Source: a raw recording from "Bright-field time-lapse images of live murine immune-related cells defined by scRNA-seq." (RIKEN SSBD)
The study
The depositors filmed single live mouse cells, then isolated each with an automated cell picker and profiled it by single-cell RNA sequencing, which gave its type. One set covers three cell lines (T cell, leukemia, hematopoietic progenitor); the other covers primary blood CD4+ T, CD8+ T and B cells.

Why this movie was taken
It is one of many recordings in a collection linking label-free images to sequencing-defined cell types, and was not chosen for any event. It is centred on one cell assigned to the leukemia line; the three lines were apparently imaged as a mixture (inferred from the file name). Greyscale transmitted light, Nikon Ti2-E inverted microscope, 20x objective, one focal plane; brightness is optical contrast and depends on focus, with no fluorescent marker. 30 frames, 1 min apart, 0 to 29 min. The field is 32 x 32 µm, enlarged 4x from 100 x 100 px (0.08 µm per pixel as shown), with fixed contrast and no frames dropped or averaged. The crop appears to be re-centred on the cell in each frame, so travel across the dish cannot be read. No treatment, stimulus or control is recorded; medium, temperature and substrate are unknown.

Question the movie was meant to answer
No movie-specific question is stated; what do the outline, surface and internal texture of this cell look like, and do they change over 29 min?

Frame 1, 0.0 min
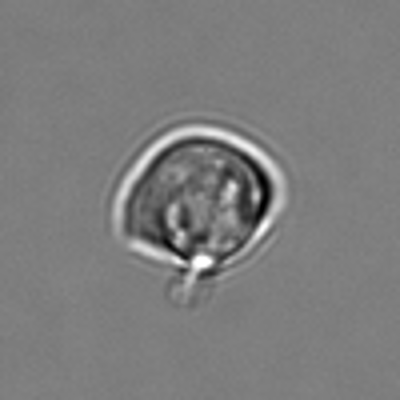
This is a single mouse leukemia-line cell, from a blood lineage whose lines usually grow in suspension or only loosely attached. In such cells a large nucleus fills most of the volume, and a thin rim of cytoplasm carries mitochondria, vesicles and granules. Beneath the membrane, an actin-myosin cortex sets the shape: even tension rounds the cell up, while actin assembly on one side and contraction on the other polarise it, as in crawling leukocytes. With no stimulus recorded, the recording asks how much outline, surface and interior change spontaneously over half an hour; identity comes from sequencing.

The cell looks intact and is already asymmetric. Its body, about 13.5 µm across at its widest and roughly 12 µm deep from dome to knob, has a smooth, broad dome on one side, and the flanks converge opposite it on a compact, highly refractile knob with a thin process a few micrometres long. This resembles a leukocyte's contracted rear, or uropod, trailing a tether, but attached debris or a small bleb could look similar, and one frame cannot show which end leads. A blunt corner beside the knob may be a cortical bulge. The continuous edge, without widespread blebs, argues against advanced apoptosis. Inside, refractile patches probably mark vesicles, organelle clusters or nuclear folds; no nuclear boundary can be assigned confidently without a label.

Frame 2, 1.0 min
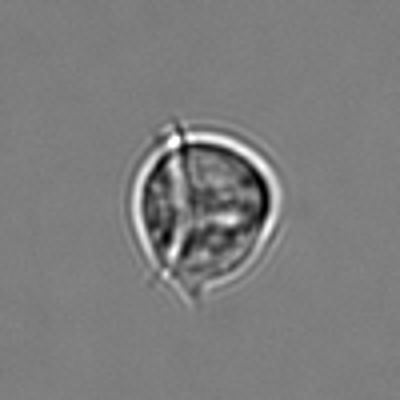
The cell has remodelled its surface within a minute: the blunt corner is gone and the body has narrowed by about 1.5 µm into a rounded teardrop. Cortical contraction could draw in a bulge this fast, but the internal texture is also rearranged, so the cell may partly have rolled and now be showing another face.

The large refractile knob has left the tapered end, where only a faint point and a small bright spot remain, while a compact knob now sits on the opposite margin. It may be the same structure carried round or a new one. This weakens my uropod reading, because a stable rear should stay with the taper.

A refractile band now crosses the cell off-centre, between the knob and the small spot. Because it meets the edge at both ends, a membrane fold or a process draped over the surface seems likelier than an organelle, though a nuclear cleft could contribute. The outline is not clearly pinched inward at both ends, so nothing here establishes a division furrow.

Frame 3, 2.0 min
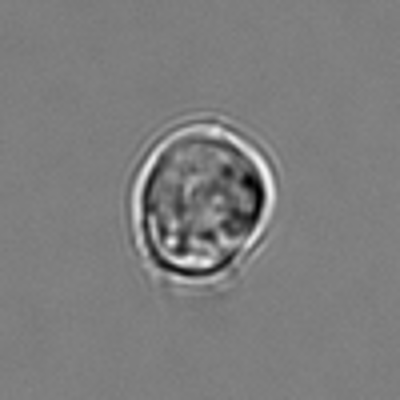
The cell has relaxed into a blunt oval, losing its pointed end within a minute while its overall width stays near 11 to 12 µm. A cortex pulling evenly could retract a short point this quickly. Rolling could equally swing it out of view, and the interior has again been redrawn, so I cannot separate the two.

The transverse band is gone and the margin knob has shrunk to a slight thickening beside a flattened shoulder. Such a short life argues against a division furrow, and fits a transient surface fold or a draped process better than a lasting nuclear cleft, unless the cleft simply turned away.

Where the taper was, the cell now ends in a rounded cap whose edge contrast is reversed, dark outside a refractile crescent. That end probably lies at a different height from the rest of the margin, so the crescent need not be an organelle layer. Small refractile and dark spots nearby could be vesicles or granules. The continuous, bleb-free edge suggests the membrane remains intact.

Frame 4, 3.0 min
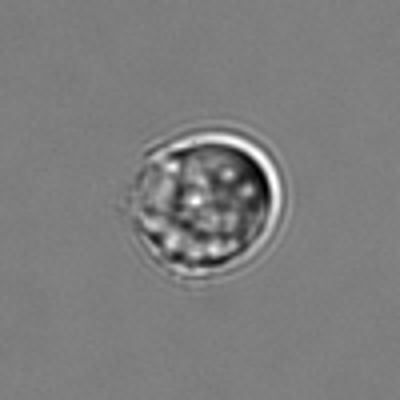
The cell has rounded up further: its long axis has shortened by about a micrometre, leaving a near-circular body roughly 11.5 µm across, and the flattened shoulder and its thickening are gone. More even cortical tension would do this, although a slight tilt could also foreshorten an oval.

Discrete refractile granules now stand out, probably vesicles, lysosomes or lipid droplets. Their pattern does not match the spots of a minute ago after any small turn or shift, either directly or with the contrast reversed as a simple change of focus might leave it. The cell may have turned partly out of the focal plane, or its organelles may have been repacked within the minute.

On one flank the refractile rim gives way to a pale, weakly outlined lobe. The cell may be extending a thin protrusion or broad bleb there, or that margin may simply lie out of focus; a faint edge does not by itself show a ruptured membrane.

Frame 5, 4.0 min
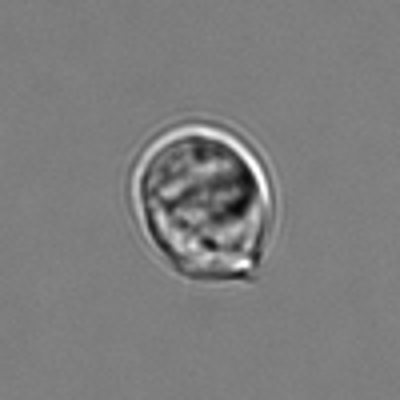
The cell has become polarised again: it has lengthened by nearly a micrometre to about 12.5 µm and narrowed to just under 11 µm, with a smooth dome facing a flattened end that has one sharp corner. A refractile spot sits inside that corner and a very short point extends beyond it, resembling the opening dome-and-knob shape in miniature. Local cortical contraction, or a membrane tether pulling on the corner, could make this.

The pale lobe is gone and its flank now has a continuous rim, which argues against a rupture there. The weakly bounded face may have turned about a quarter circle to become the flattened end. The granules cannot be matched to the new oblique bands, so rolling and real rearrangement of the interior both stay open. A lasting specialised end, seen from changing angles, could explain the recurring asymmetry as well as repeated remodelling, and would partly revive the uropod idea; minute-spaced frames cannot decide.

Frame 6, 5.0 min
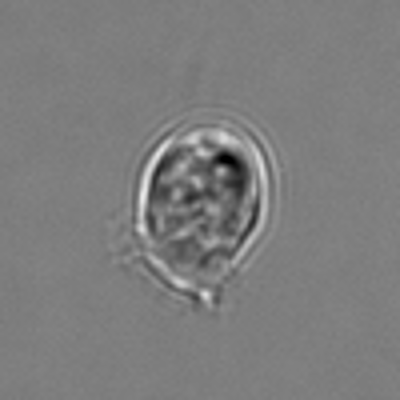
The cell has polarised more strongly. It has lengthened by roughly 2 µm to nearly 15 µm, tip included, and narrowed slightly to just under 11 µm, turning the flattened end into a taper with a small refractile knob at its tip. Contraction around the flanks, or pull from a tether at the tip, could stretch it this way; tilting back into the focal plane would also lengthen the outline. The knob's return at the tapered end favours a lasting specialised pole, as in a uropod, over a new point made each time.

A second corner has appeared on one flank, with faint wisps reaching beyond it. These are probably filopodia, retraction fibres or membrane tethers, though clinging debris is possible. Retraction fibres would imply adhesion, which this crop cannot show.

The tapered end looks smoother than the granular body, as if the larger organelles, perhaps including the nucleus, sit toward the dome. A dark crescent around a refractile spot there could be a vacuole or a surface pit.

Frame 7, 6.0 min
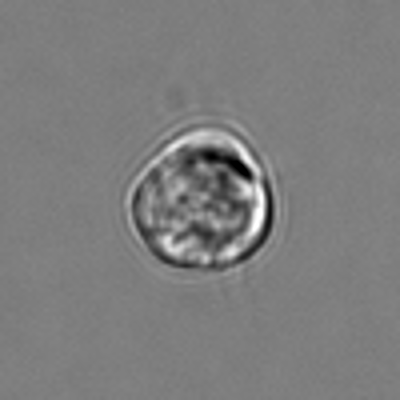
The cell has drawn in its tapered end and rounded up: it has shortened by about 3 µm and widened by nearly 1 µm, leaving a body about 11.5 µm across in both directions. Cortical tension pulling the point in would push cytoplasm outward and widen the body like this. Tilting alone would not widen an axisymmetric cell, so real reshaping is probably involved, but the reversed edge contrast around the blunt end suggests some tilt too. The knob and flank wisps have gone, retracted or turned out of view, so a lasting uropod remains unproven.

On the dome side, a smooth cap without visible granules now sits beyond a thick dark band, with a shallow notch where one flank meets the body. It could be a broad bleb or an actin-rich protrusion excluding organelles. The band extends from a dark patch already present there, which favours local growth, but the previously smooth tapered end could instead have swung round. The edge remains continuous, with no sign of rupture.

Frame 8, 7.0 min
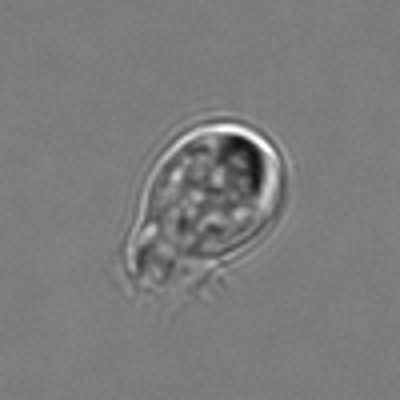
The cell has polarised again, more strongly than before. It has stretched from about 11.5 to roughly 16 µm and narrowed to about 10.5 µm, keeping its dome but pushing out a broad, waisted lobe opposite. Cytoplasm squeezed by cortical contraction, or a locally adhering end, could produce this. Simultaneous narrowing again points to real reshaping, although tilting back could contribute to the length.

The lobe is pale, with irregular filaments fraying from its edge and from the adjacent flank. These look like filopodia, ruffles or retraction fibres, so the end could be a spread uropod or a protruding front; direction of travel is hidden. Granular material now enters the lobe, so organelles are not always excluded from this end, as I suggested at 5 min.

The cap opposite has thinned to a smooth rim, with granules nearer the membrane, as when a bleb refills or retracts. The dark band persists on the dome side, favouring a local structure there over the old tapered end swinging round.

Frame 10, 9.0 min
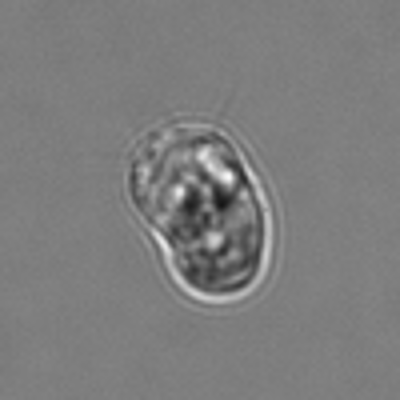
The cell stays elongated at about 15 µm but changes from a teardrop to a bean, with a shallow bend on one flank. At 8 min it still had a smooth dome and a pale, frayed end, which had swung by about an eighth of a turn and drawn in slightly. By 9 min a smooth, narrower, strongly rimmed lobe lies where the frayed end was, and the weakly outlined end, with granules at its margin and faint wisps beyond, lies almost opposite.

One lasting specialised pole, carried round as the cell turned, would explain this pairing of pale edge and wisps. The cell could instead have retracted that end and built another opposite, which minute-spaced frames cannot exclude. Local cortical contraction could make the bend; because it indents only one flank, it is not good evidence for a division furrow.

The dark band was gone by 8 min, so I relied too much on it as a lasting dome structure. The refractile bodies near mid-cell could be organelle clusters or surface folds. The edge remains continuous, without widespread blebs.

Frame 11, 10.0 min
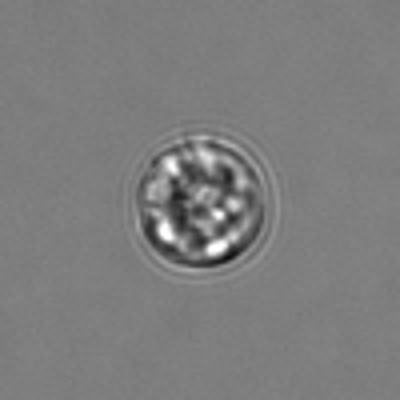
The cell has lost its bean shape within a minute and now presents an almost circular outline about 10 to 10.5 µm across, down from nearly 15 µm long. Its long axis has probably tipped toward vertical, so that we look at it nearly end-on. The new diameter is close to the former width, and smaller than the roughly 11.5 µm outline at 3 and 6 min. A cell that only rounded up at constant volume, with depth similar to its width, should have widened. Cortical rounding may still contribute, since the flank bend and pale, wispy end are gone, but its height is hidden. A tracking switch to another cell also cannot be excluded in a recentred crop.

The refractile rim has become mostly dark, supporting a different height or focus. Bright granules now ring much of the periphery, probably vesicles, lipid droplets or organelle clusters around the nucleus, though none can be matched to earlier ones. The smooth edge shows no blebbing or furrow.

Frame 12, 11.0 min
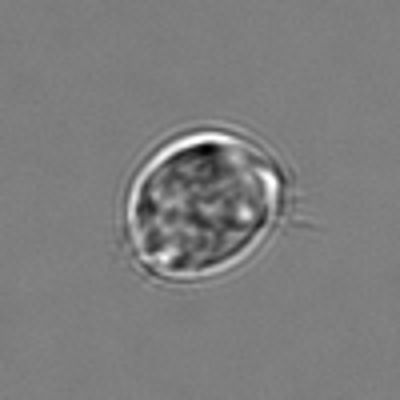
The cell has gone back to an oval of about 13 by 11 µm, with a bright rim around most of it. Its outline covers roughly a third more area than a minute ago. Swelling that much and regaining an axis so quickly is unlikely, so the cell has probably tipped back onto its side, perhaps also flattening slightly. This supports the end-on reading at 10 min. The return of a wispy end makes a tracking switch less likely, without excluding it.

That end is blunt, with a refractile crescent inside a dark edge, and a few fine, straight processes reach about 3 µm beyond it. They could be filopodia, retraction fibres or membrane tethers. Crescent and wisps now share one end, so the earlier reversed-contrast caps may have been the same specialised pole seen out of focus.

The peripheral granules have given way to fine mottling, with bright spots near both ends. That ring probably depended on viewing angle and focus, so I should not have suggested organelles surrounding the nucleus.

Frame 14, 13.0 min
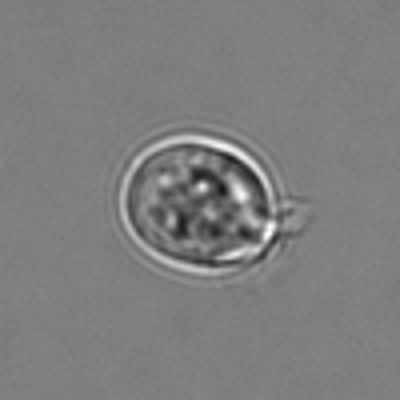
The cell keeps roughly the same projected size while redistributing its surface processes. From an oval of about 13 by 11 µm it becomes nearly round, about 12 µm across, at 12 min, then an oval again at 13 min. The similar area suggests modest reshaping or rolling, without another end-on turn like that proposed at 10 min.

At 12 min the cell carries two processes at once, about a third of its circumference apart: a dark, tapered spike over 2 µm long, and a short refractile one beside a flattened stretch of edge. This weakens my suggestion that one specialised pole explains the wisps.

By 13 min a single fan about 3 µm long projects from one end, with a pale area between fine ribs. It could be a thin actin-supported ruffle with filopodia, or a cluster of membrane tethers; it may be new or one of the earlier processes rolled round. The adjoining refractile crescents could be surface folds. Granules cannot be matched, and the smooth dome shows no widespread blebbing.

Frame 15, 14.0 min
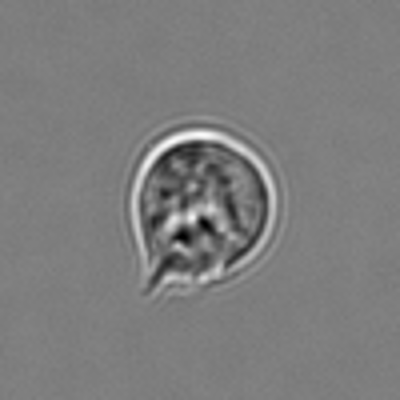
The cell has drawn its surface activity into one broad, flattened face: a smooth dome about 11.5 µm across now ends in an irregular refractile base, with a dark spike about 2 µm long at one corner. The adjoining flank runs almost straight into the spike, as a membrane would under pull from a tether or contracting cortex. The projected size is similar, so this needs only modest reshaping or rolling.

The fan has gone, and the spike lies about a third of a turn from where it projected. The cell may have rolled, or retracted the fan and formed the spike anew. A spike beside a flattened edge recalls 12 min, so the two processes there could be corners of one broad pole; I may have discounted a single specialised pole too readily.

Inside, a refractile arc with two dark bodies lies toward the base, probably clustered organelles or surface folds, while one flank looks smoother beyond a dark line. That line could be a nuclear edge or a fold. The dome shows no blebs.

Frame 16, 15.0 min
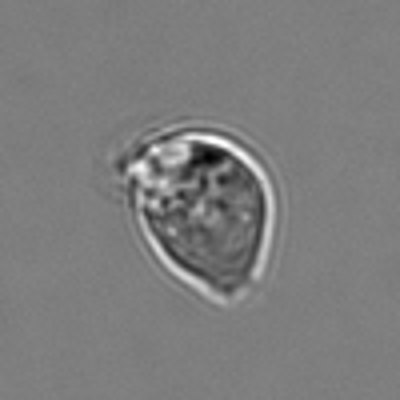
The cell now shows two distinct asymmetries. It has stretched into an egg about 14 µm long and 11.5 µm wide, with one end narrowing to a blunt point. The irregular, refractile pole with its knob and faint wisps sits well away from that point, a little over a quarter turn from where the ragged base lay. The cell has probably rolled, carrying the pole round, although retraction and rebuilding remain possible. This corrects my habit of treating the taper and the wispy pole as one structure: local contraction or a pull at the tip can apparently shape the taper elsewhere.

The granules are concentrated in the half beside the wispy pole, while the tapered half is finely textured. Polarised leukocytes often gather organelles behind the nucleus, so the smooth half may hold the nucleus, but faint curved lines there could be edge fringes. The dark patch under the membrane could be a vacuole or a surface pit. The rim fades beside the tip, probably a thin or out-of-focus margin; no widespread blebbing appears.

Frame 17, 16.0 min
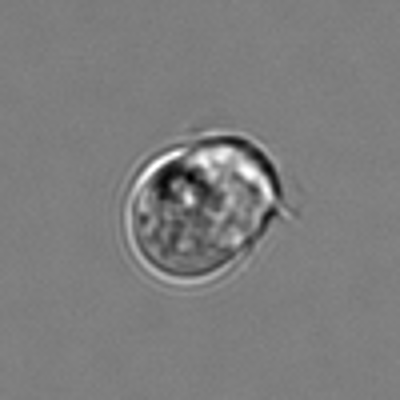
The cell has drawn in its blunt point, shortening from about 14 to 12.5 to 13 µm while its width barely changes. Cortical tension could retract the point within a minute. Because the width did not grow to compensate, some tilt or unseen thickening probably contributes.

A fine, straight process just over 2 µm long now leaves a sharp corner where a dark-edged refractile crescent meets a straightened flank. This arrangement suggests a membrane tether or retraction fibre under pull, though a filopodium is possible. It lies almost opposite the previous wispy pole, but only about a fifth of a turn from the lost taper. Rolling could have carried either site there, or the cell could have made a new process; the earlier pole's wisps are no longer visible.

The finely textured half has disappeared and mottling fills most of the body, weakening my suggestion of a nucleus there. The dark patch, now enclosing a refractile spot, may be the earlier one, but vacuole and surface pit remain indistinguishable. The crescent probably reflects an edge at another height, and no blebbing appears.

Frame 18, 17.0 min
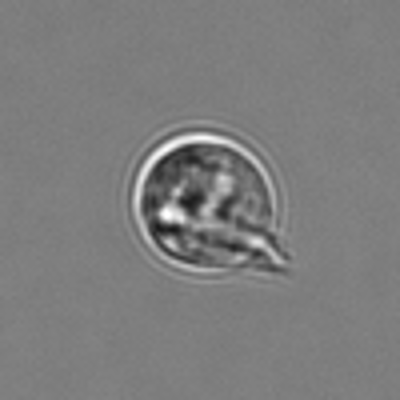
The cell has gathered its asymmetry into one stout, tapered tail, while the rest rounds into a smooth dome about 11 µm across. The tail reaches roughly 3 µm beyond the dome, only about a tenth of a turn from where the fine process stood. It is probably the same pole, thickened as contraction squeezed cytoplasm and membrane into it or swung into fuller view. This resembles a uropod, but the direction of travel is hidden. The reversed-contrast crescent has given way to a regular refractile rim, supporting a change in tilt.

A refractile streak runs from the tail's core well into the body and ends near a bright spot by the opposite margin. It recalls the band at 1 min, and its continuity with the tail favours a surface fold or ridge rooted at this pole, though aligned organelles could contribute. Neither flank pinches in, so it is not a division furrow. The dark patch with its bright centre cannot be matched to the new dark bodies.

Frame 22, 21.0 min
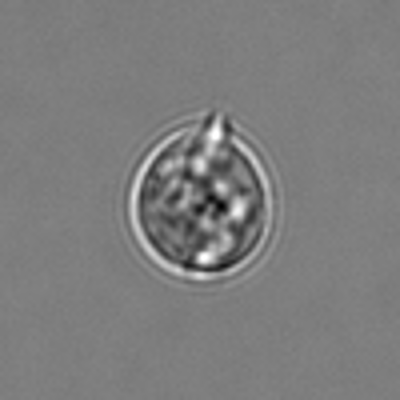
The cell keeps forming and losing narrow processes on a body that otherwise stays about 11 to 12 µm across. At 18 min a stout spike about 2 µm long and a second, finer process beside a straight, granular strip of margin stand nearly opposite each other. Two such sites in one frame cannot be corners of one broad pole, as I suggested at 14 min, so the cell can probably build or anchor processes at separate places.

By 19 min one short process remains visible, with a refractile streak running from it deep into the body, again favouring a surface ridge or fold rooted at a process. At 20 min the process is gone, but similar dark bodies still flank a bright patch, so a large in-plane turn seems unlikely. By 21 min a bright-cored point returns near the same site. The cell may have retracted and rebuilt it, or tipped it out of view; the crescent opposite at 20 min suggests some tilt. The smooth, bleb-free outline still shows no division furrow.

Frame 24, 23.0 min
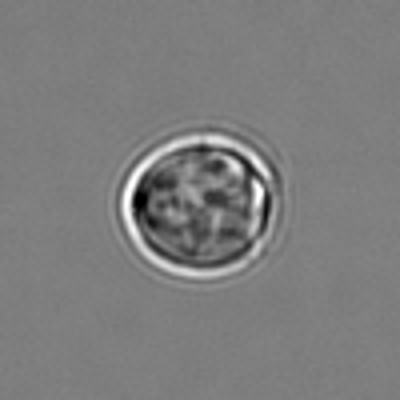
The cell has dismantled its pointed process and rounded into a smooth, slightly oval body of about 12 by 11.5 µm. At 22 min the bright-cored point had given way to a blunt, partly dark-edged arc bearing fine wisps just over 2 µm long, while a smaller point marked one flank about a fifth of a turn away. The cell may have drawn the broad point in, exposing filopodia or membrane tethers, or tilted that pole. A refractile streak again ran inward from the wisps, favouring a rooted surface fold.

By 23 min neither process is visible, and a crescent lies near the flank point's position, about a quarter turn from the wisps. The old pole could have rolled there, or the flank could have formed its own cap, so the crescent need not mark one lasting pole. The bright granules have dimmed, probably through altered height or viewing angle rather than organelle loss. The dark patch opposite could be a vacuole or a surface pit. No blebs or furrow appear.

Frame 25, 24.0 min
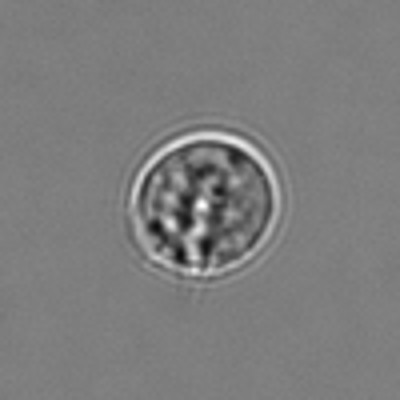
The cell has kept its size, a nearly circular body just under 12 µm across, but its asymmetry has moved. The crescent is gone and an even refractile rim has replaced it, while about a quarter turn away a slightly flattened, thinly rimmed margin carries a faint wisp reaching between 1 and 2 µm out. The wisp could be a filopodium or membrane tether. Rolling could have carried the pole there, but if the dark spot near the margin is the earlier dark patch, it shifted only slightly and the opposite way, favouring tilt or separate sites over a simple in-plane turn.

A refractile streak again runs inward from the wisp's base, ending in a bright spot near the cell centre. This strengthens the link between streaks and processes, but its beaded form and flanking dark bodies mean a row of organelles is as plausible as a surface fold. It stops mid-cell without indenting the outline, so it is not a furrow.

Bright granules have returned, mostly on the streak's side, supporting an optical cause for their earlier dimming.

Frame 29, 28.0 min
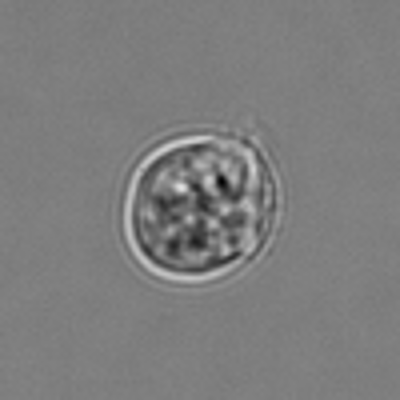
The cell gathers its surface activity into one broad pole, then loses that arrangement while its body stays about 11 to 12.5 µm across. At 25 min the faint wisp has become two groups of parallel processes up to about 4 µm long, probably filopodia, retraction fibres or membrane tethers, growing out or tipping into focus. By 26 min the pole is flattened between two refractile corners about 5 µm apart. A streak runs inward from each, favouring paired surface ridges or folds, perhaps raised by cortical contraction, over the row of organelles I weighed at 24 min.

At 27 min the cell is oval again, with fine straight processes about a third of a turn from that pole and two bright spots flanking another side. By 28 min a double-edged crescent spans the side between those spots, with faint wisps at one of its ends. That face has probably tilted, with its two edges at different heights, rather than grown a new cap. Rolling and rebuilding remain inseparable, and the intact outline shows no division furrow.

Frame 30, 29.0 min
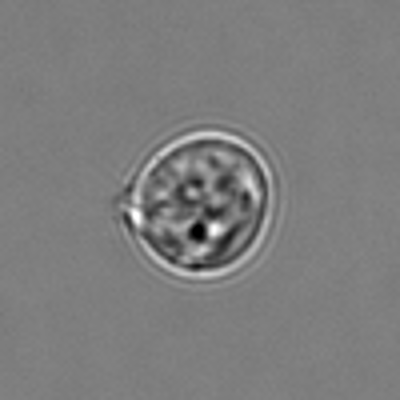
The cell ends the recording rounder, with a nearly circular body about 11 to 11.5 µm across. Where the double-edged crescent lay, the cell now shows an even refractile rim, and a short, bright-cored point with a faint wisp of about 1 µm stands almost opposite. The cell may have turned by roughly half a circle, but the interior does not support a simple turn in the plane: a dark body with a bright partner appears in each frame, yet the later one is larger and darker, and the remaining texture matches no better after a half turn than in unrelated frames. The cell has more likely rolled out of the plane, or drawn in one pole and built another.

Across 29 min the cell repeatedly polarised and rounded, showing processes without widespread blebs or a division furrow. This probably reflects a dynamic cortex combined with rolling; whether one lasting pole exists remains unresolved.

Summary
This leukemia-line cell stays compact while its surface is repeatedly reshaped. Its actin-myosin cortex probably does this work, with even tension rounding the body and local contraction, protrusion or tether pull polarising it. Part of the apparent change is probably rolling and tilting.

At 0 min the cell was a dome with a refractile knob and thin process. It rounded by 3 min, stretched to nearly 15 µm with a knobbed taper at 5 min, rounded at 6 min, and reached about 16 µm with a frayed, waisted lobe at 7 min. At 10 min its outline fell to about 10 to 10.5 µm, probably an end-on view, then recovered by 11 min with fine processes.

Afterward the body mostly stayed 11 to 13 µm across, apart from a 14 µm egg shape at 15 min. A stout tail stood out at 17 min, paired sites at 18 min and parallel processes at 25 min, before the cell ended nearly round with one short point. It showed no division furrow, widespread blebbing or visible rupture.

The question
The movie answers this partly. The outline clearly changes between round, oval and tapered, as 5, 7, 17 and 29 min show. The surface is mostly smooth, with an intermittent pole carrying a knob, tail, crescent or fine processes up to about 4 µm long (0, 11, 17 and 25 min). The interior is mottled with refractile granules and dark bodies. Its pattern is redrawn almost every minute, so that consecutive frames usually match no better than unrelated ones; 19 to 20 min is the clearest exception.

Simultaneous lengthening and narrowing at 5 and 7 min supports real reshaping. The texture changes are less informative, because rolling, tilt and focus could produce them. No nucleus or organelle can be identified confidently. Of two other leukemia-assigned cells from this collection, one alternates between rounding, tapering and fraying in the same way, while the other is larger and spread, so one cell cannot define its type.

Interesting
1. The cell often concentrates its processes at one pole (0, 11, 17, 29 min), although 12 and 18 min show separated sites. This could be a lasting uropod-like pole: the stout tail, about 3 µm long, is at the lower end of the 3 to 5 µm reported for T-cell uropods [PMC2276041], and some human chronic lymphocytic leukemia cells polarise spontaneously [PMC7010256]. In the similar leukemia cell, a compact dark body kept to the side away from the process for the first ten minutes while both shifted round, as a carried pole would predict. I am still unsure here; labelling ezrin or CD44 with F-actin and filming in 3D every few seconds would separate a carried pole from rebuilt ones.

2. Refractile streaks run from processes into the body at 17, 19, 22, 24 and 26 min. They could be contractile surface folds, cytoskeletal bundles or organelle rows. The association is moderately convincing but its nature is unknown. Membrane, tubulin and mitochondrial dyes with confocal sections would identify them, and blebbistatin would test contractility.

3. The cell appears to turn end-on at 10 min, and its marked pole changes sides between 28 and 29 min, but the interior does not follow a simple turn in the plane. Rolling out of the plane, through weak adhesion, medium flow or its own tethers, could cause both; so could fast internal rearrangement. I am moderately confident about the tilt at 10 min, and not about a half turn at the end. Surface-bound beads, compared between adhesive and passivated dishes with flow tracers, would test it.

